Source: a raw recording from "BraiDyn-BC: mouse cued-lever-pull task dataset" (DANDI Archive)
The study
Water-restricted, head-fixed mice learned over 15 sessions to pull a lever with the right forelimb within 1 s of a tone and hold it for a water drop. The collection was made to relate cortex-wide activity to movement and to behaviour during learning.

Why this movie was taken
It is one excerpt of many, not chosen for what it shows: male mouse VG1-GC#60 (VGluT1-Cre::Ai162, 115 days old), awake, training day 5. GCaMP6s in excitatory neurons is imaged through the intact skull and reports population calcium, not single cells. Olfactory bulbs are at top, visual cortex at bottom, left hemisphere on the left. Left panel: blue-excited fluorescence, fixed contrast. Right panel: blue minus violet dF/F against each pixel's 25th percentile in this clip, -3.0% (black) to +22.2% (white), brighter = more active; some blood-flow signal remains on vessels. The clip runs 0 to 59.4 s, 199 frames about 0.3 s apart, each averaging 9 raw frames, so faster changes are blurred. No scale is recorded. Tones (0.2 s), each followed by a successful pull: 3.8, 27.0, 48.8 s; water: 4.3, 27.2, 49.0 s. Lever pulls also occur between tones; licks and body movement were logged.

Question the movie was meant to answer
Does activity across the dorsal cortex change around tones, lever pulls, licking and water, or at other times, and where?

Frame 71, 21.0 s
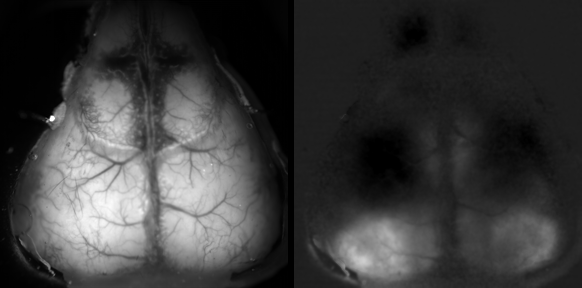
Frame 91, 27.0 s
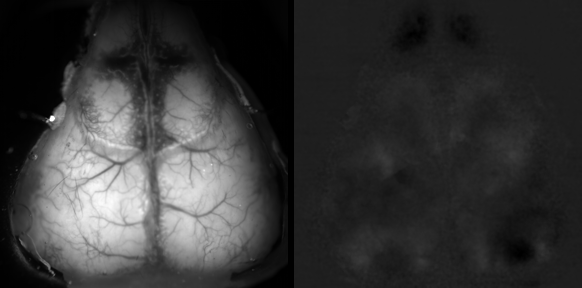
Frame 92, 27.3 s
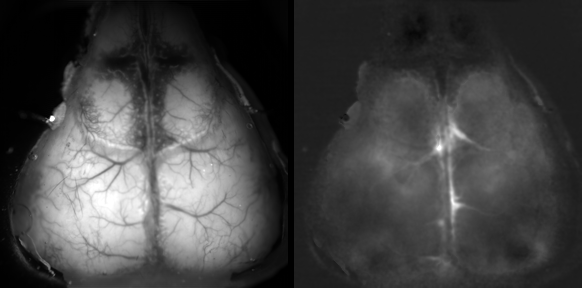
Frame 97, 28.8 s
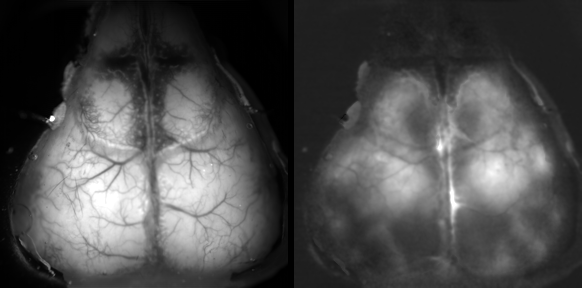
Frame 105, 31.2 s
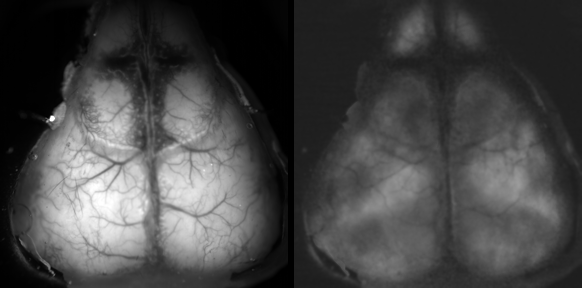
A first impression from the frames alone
Strong paired frontal activation in a still, non-licking mouse. Seen: compact anterolateral frontal foci are active at 23.7 and 25.2 s, in much the same place as the pre-pull foci of 3.9 s, while somatosensory cortex and the bulbs are below baseline. From the notes: no pull or lick is logged and body movement is 0.3 of the session average, and activity ends about 1 s before the tone. Known: this region overlaps mapped tongue-jaw motor cortex. Inference: it could be withheld licking, reward expectation, jaw movement that misses the spout, or a spontaneous event. The lack of somatosensory response hints at motor preparation without movement feedback.

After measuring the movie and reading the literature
Frontal cortex lights up without logged licking
With no lick or lever pull logged, matching patches of a mouse's frontal cortex switched on for about two seconds, and a similar pattern returned in the same mouse at rest with no tones or water, but whether its face was really still is unknown.

What could not be tested comes first: no face video was available, so 'still' means only a quiet load cell and no tongue contact with the spout.

Mouse frontal cortex contains a lateral field tied to licking. The first reader saw it light up on both sides, and the pixels agree. One episode of two pulses, 5.2% at 23.7 s and 7.3% at 25.5 s, stands far above a quiet SD of 0.64%, matches between hemispheres, and appears in blue fluorescence alone with drift of at most 0.05 px. Nine-frame averaging could blur but not create it. The somatosensory dip is less secure: it touches the display floor and shrinks in blue alone. Visual cortex is also active in the second pulse, and a brief pull ended 1.3 s before onset.

Does it recur? In 1 of 5 other movies, clearly: the same mouse at rest, without tones, water or detected licks. Three episodes survive subtraction of that clip's quiet level, and the best has a frontal map match of 0.89, above all 500 surrogates. Thus a tone or available reward is not required in this mouse. The limits matter. About 23% of arbitrary main-movie frames match the rest clip as well, visual cortex does not take part at rest, and the whole-cortex match ranges from 0.16 to 0.73. In #61 the map match is no better than chance; in #117 it lies beside a much larger event; the same mouse on day 2 shows none, and #63 only one isolated frame.

Is it preparation? Episodes are not closer to the next pull than other quiet frames in 3 of 3 movies tested, only 1 of 6 pull-free gaps here contains one, and 0 of 9 on day 2. Nor is body movement significantly lower than in comparable frames. A fixed waiting signal is therefore unlikely, though learned expectation cannot be excluded.

My best account is an uncued frontal event accompanying small unlogged face movement (about 0.45). Evidence for movement is mixed: the bulb signal falls in the main movie only, and lateral somatosensory cortex rises in some rest episodes but not at the main peak. A movement-free spontaneous event and expectation remain at about 0.2 each. Interictal-like activity (about 0.1) is typically briefer and larger, but 0.3 s frames cannot settle it.

The dataset paper does not describe this in the text read. The nearest result is focal ALM delay activity in trials without jaw movement (PMC8285666). What remains new is small: one uncued bilateral episode and a similar frontal map at rest, in a single mouse.

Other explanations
1) Spontaneous frontal event with no movement at all (about 0.2). For: recurs at rest. Against: stillness rests on a load cell and spout contact; no significant link to low movement.
2) Reward expectation, withheld lick or pull, timing of the next tone (about 0.2). For: peak is 2.8-3.1 s after the last pull and the rule is 3-4 s restarted by pulls; weak rise before the 3.8 s tone. Against: occurs at rest; absent before 48.8 s; present in 1 of 6 pull-free gaps over 3 s here (three of the other five follow reward or licking bouts, but 15.2-19.1 and 44-48.9 s reached only 0.8 and 1.8%) and 0 of 9 on day 2; not closer to the next pull than other quiet frames in 3 of 3 movies tested. Habitual expectation at rest after 15 training days is not excluded.
3) Interictal-like event of a GCaMP line (about 0.1). For: reported events are bilateral and anterolateral; two other mice here show whole-cortex events to 14 and 31%. Against: 3-8%, up to 2.5 s, irregular; the paper's events are brief and over 10%, and it saw none in 7 Slc17a7-Cre;Ai95 mice. Ai162 is not in the passages read, there is no electrophysiology, and 0.3 s frames prevent a width test.
4) Artefact (about 0.02): contradicted by blue-only signal and drift.
For the committed face-movement reading: foci are active in lick bouts; bulb signal is low (-2.13 vs 0.26%, p 0.04), but this is post hoc and not significant at rest (0.28) or in #61 (0.16). The lateral somatosensory ROI, nearest to the face area, was -0.2% at the main peak (against) and 4.9, 3.8 and 1.7% in some rest episodes (for).

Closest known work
PMC8285666 (opened) is nearest: through-skull wide-field imaging; in quiet trials without jaw movement, delay activity before licking is localised to ALM, while tongue-jaw cortex is transiently suppressed. Same: focal ALM-region activity in non-licking mice. Differs: theirs is cued, learned, trial-averaged, one hemisphere, with jaw video. Left as new: a single uncued bilateral episode and a similar frontal map at rest in one mouse, without jaw video. PMC10255067 (opened): ALM firing tied to spontaneous licks and forelimb pulls. PMC12871110 (opened): resting cortical motifs, some preceding forepaw movement; no matching map in passages read. PMC5604087 (opened): bilateral anterolateral epileptiform events. PMC6510533 (not opened, abstract): ongoing activity is largely bilateral. PMC6608481 and PMC6768091 could not be opened.

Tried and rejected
Artefact checks (blue-only, drift, duplicates, saturation): do not explain it. Averaging and excerpting: 9-frame averages cannot create it but hide onset order and brief spikes; the 25th-percentile baseline and -3% floor exaggerate or clip the S1 dip and shift episode counts between clips (6 to 3 at rest). Time to next pull: null, main 1.9 vs 1.3 s, rest 2.6 vs 1.8, #61 1.15 vs 0.95. Body movement: null. Olfactory bulb drop: main movie only, p 0.04, post hoc. Map match alone: also exceeds 0.7 at 18.6 and 47.4 s in the main movie with frontal signal of only 0.5-0.7%, so correlation without amplitude is not enough. Repeat in other mice: #61 best r 0.75 against a surrogate 95% level of 0.75, not above chance; #117 0.83 against 0.75 in frontal cortex, but 0.66 against 0.70 for the whole cortex and in frames leading into a far larger event. Earlier draft's 'low-movement pauses' and '3 of 5 movies' claims are withdrawn.

